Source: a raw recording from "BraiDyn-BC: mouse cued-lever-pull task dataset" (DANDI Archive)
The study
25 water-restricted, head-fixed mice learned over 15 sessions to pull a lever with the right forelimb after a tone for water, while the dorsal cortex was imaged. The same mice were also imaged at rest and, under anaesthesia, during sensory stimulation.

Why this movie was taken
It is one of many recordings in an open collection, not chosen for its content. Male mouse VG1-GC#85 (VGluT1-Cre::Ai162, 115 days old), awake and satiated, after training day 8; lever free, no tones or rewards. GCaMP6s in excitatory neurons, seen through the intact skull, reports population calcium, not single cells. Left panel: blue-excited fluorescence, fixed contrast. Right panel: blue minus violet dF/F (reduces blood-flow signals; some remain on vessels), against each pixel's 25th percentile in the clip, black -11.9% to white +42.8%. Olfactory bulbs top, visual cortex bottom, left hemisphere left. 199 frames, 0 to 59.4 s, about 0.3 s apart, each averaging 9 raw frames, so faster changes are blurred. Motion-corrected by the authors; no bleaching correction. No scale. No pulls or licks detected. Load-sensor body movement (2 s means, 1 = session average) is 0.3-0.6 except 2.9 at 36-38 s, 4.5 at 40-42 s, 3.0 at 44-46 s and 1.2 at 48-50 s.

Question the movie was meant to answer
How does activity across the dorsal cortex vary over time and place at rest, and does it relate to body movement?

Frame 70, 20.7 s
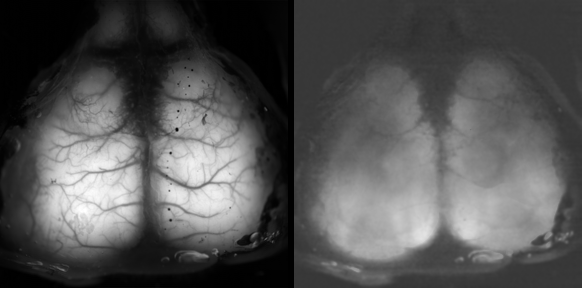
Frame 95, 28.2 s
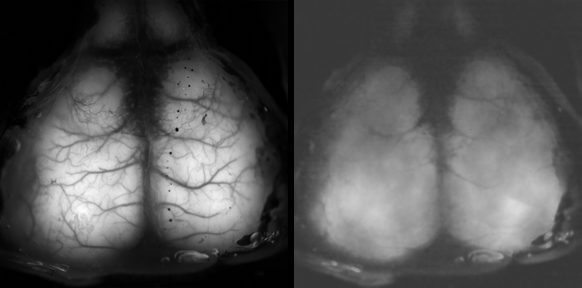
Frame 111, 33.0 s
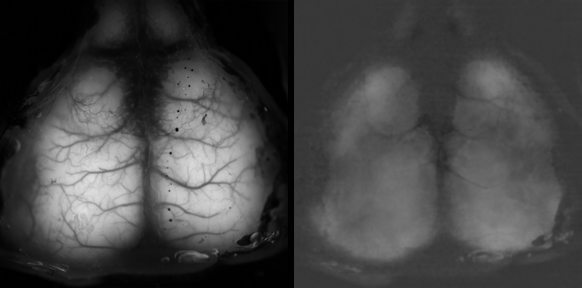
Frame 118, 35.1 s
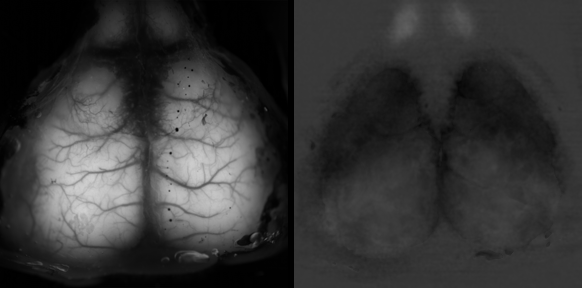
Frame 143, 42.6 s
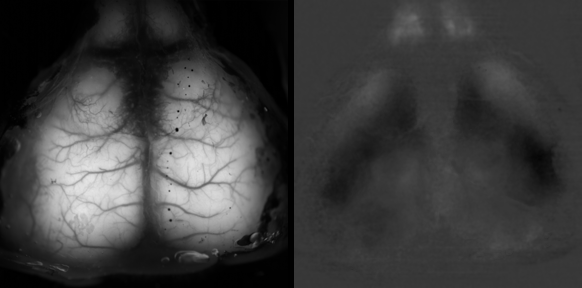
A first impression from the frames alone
Cortex goes quiet as the olfactory bulbs switch on, before detected body movement. Seen: between about 34.5 and 35.4 s frontal and then posterior cortex drop below reference while both bulbs brighten. The large seesaw then stops for over 10 s. The load-sensor mean is still low and first rises in the 36-38 s bin. Opposite signs in bulb and cortex argue against uniform dimming. Inference: an arousal step with sniffing may end synchronous cortical bouts and precede movement. There is only one such onset, and blood volume may add to the cortical drop.

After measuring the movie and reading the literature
Drowsy cortex rouses as olfactory bulbs brighten
In one event, a still mouse's slow front-versus-back cortical seesaw collapsed, the whole cortex briefly dimmed and both olfactory bulbs brightened just before or as body movement began, which looks like an arousal from rest or light sleep of a kind already described.

What cannot be tested comes first. Only one event is available, with no EEG, pupil, face or breathing record, and movement only in 2 s bins. A substitute movement trace from image motion failed its control. State, cause and order relative to movement stay open.

What is seen is solid for that event. During half a minute of stillness, posterior/midline cortex and the anterolateral strips brighten in turn; one opposite-signed pattern carries 83% of the variance. The cortical signal then slides down for several seconds and drops at 34.8-35.4 s in every cortical pixel, in uncorrected blue too (median -8.8%). Both bulbs exceed their earlier maximum from 35.1 s. The image does not shift and background is stable. The seesaw stops and resumes near 57.6 s.

Much went against the first reading. Cortex starts falling before the bulbs brighten. Blue signal recovers within about a second, and the lasting low in the corrected panel partly reflects a rise in the implied violet reference. All three later bulb rises here accompany cortical increases. Across six movies, cortex fell in all bands with 2 of 29 bulb rises, and 37 of 44 comparable cortical drops had no bulb rise. The drop itself is only the fourth largest in the movie by its smallest regional fall. The last still bin is already slightly raised, and no movie shows a bulb lead in 2 s bins. So neither a bulb-driven silence nor a reliable lead survives. What does repeat, in 6 of 6 movies, is bulb signal rising with body movement (r 0.47-0.84), in line with the source paper's bulb-pupil match around lever pulls.

I read the event as an arousal from a low-arousal state. Implied violet swings about 20%, the most of six movies, and climbs as expected if blood volume falls; sleep enlarges blood volume and waking constricts vessels (PMC7758068). NREM and drowsy cortex alternate between occipital and anterolateral networks (PMC9653484). But awake mice at sustained rest show much the same decoupling, which ends before locomotion (PMC10592480), so sleep is about as likely as quiet wake. Bulb breathing signals returning at microarousals (PMC4877487) make sniffing plausible, not shown.

The nearest paper, PMC10592480, already has the cortical sequence over many onsets. What is left is one example with bulb calcium added. Averaging and baseline choice could blur timing and exaggerate the later low, but not create the drop in blue. The other five movies hardly enter the seesaw state (0-7% of windows, against 41% here), so they neither confirm nor refute the sequence.

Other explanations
(a) Sustained quiet wake turning into movement preparation (no sleep), about 45%, included above: fits PMC10592480 closely; the very large implied violet swing is the main hint of something deeper. (b) REM-to-wake, under 10%, part of the sleep share: posterior/medial dominance fits, but repeated anterolateral phases and return of the seesaw about 22 s later fit less well. (c) Blood-flow or correction artefact for the onset, under 5%: uncorrected blue falls sharply while implied violet rises slowly, and falling blood volume would brighten blue. It does distort the low corrected signal afterwards. (d) Image motion or focus, under 3%: 0 px shift, stable background, opposite signs in bulb and cortex. (e) Bulb silencing cortex, about 3%: cortex declines first; 3 of 3 later rises here go with cortical rises. (f) Chance overlap of an ordinary cortical trough with an arousal-linked bulb rise, about 20% and compatible with the arousal reading: 37 of 44 comparable shared drops have no bulb rise. (g) Movement already under way in 34-36 s: not excluded.

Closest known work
Nearest: PMC10592480 (opened, passages). Wide-field neuronal and hemodynamic imaging, awake mice: at sustained rest anterior-lateral frontal cortex is strongly variable and decoupled from posterior cortex; its variance starts falling more than 2 s before locomotion as pupil and whisking begin to rise. Same sequence over many onsets; differs in that no bulb result appears in the passages read. PMC9653484 (opened, passages): mesoscale calcium with EEG; NREM alternates between occipital and anterolateral patterns, occipital more before and anterolateral more during microarousals; similar in drowsy wake. Same seesaw; differs in scored sleep and global-signal removal, which would hide a shared drop. PMC7758068 (opened, passages): large blood volume in sleep, rapid constriction on waking; same sign, no cortex-wide calcium. PMC4877487 (opened, passages): bulb breathing rhythm lost from LFP in NREM, returns at microarousals; LFP, not calcium. PMC11209646, PMC7758730: abstracts only. Left as new: only bulb calcium seen together with the cortical seesaw's end, in one event.

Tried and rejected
Bulb rises silence cortex: rejected (all bands fall >3% in 2 of 29 corrected, 3 of 29 in blue). Bulb leads movement: not supported; lag 0 is best in all 6 movies and in 5 of 5 others the bulb-lagging shift exceeds the bulb-leading one; here they are equal, 0.37 and 0.35. Image motion as a 0.3 s movement trace: failed its control, r with load sensor -0.20 to 0.40 over 6 movies, so the apparent first jump here at 37.2 s is not counted. Unique size of the drop: rejected. First bulb mask too small (424 px), replaced by 1547 px. Scripts failing: checks, rerun in 8 and 25.
Could processing produce it? 9-frame averaging blurs onsets to 0.3 s, and the 2 s load bins prevent ordering. The per-clip 25th-percentile baseline sets what counts as below reference but cannot create the frame-to-frame drop. Blue-minus-violet with unit weight exaggerates the later low; blue alone keeps the onset. The clip is a 60 s excerpt, so only one seesaw ending could be seen.

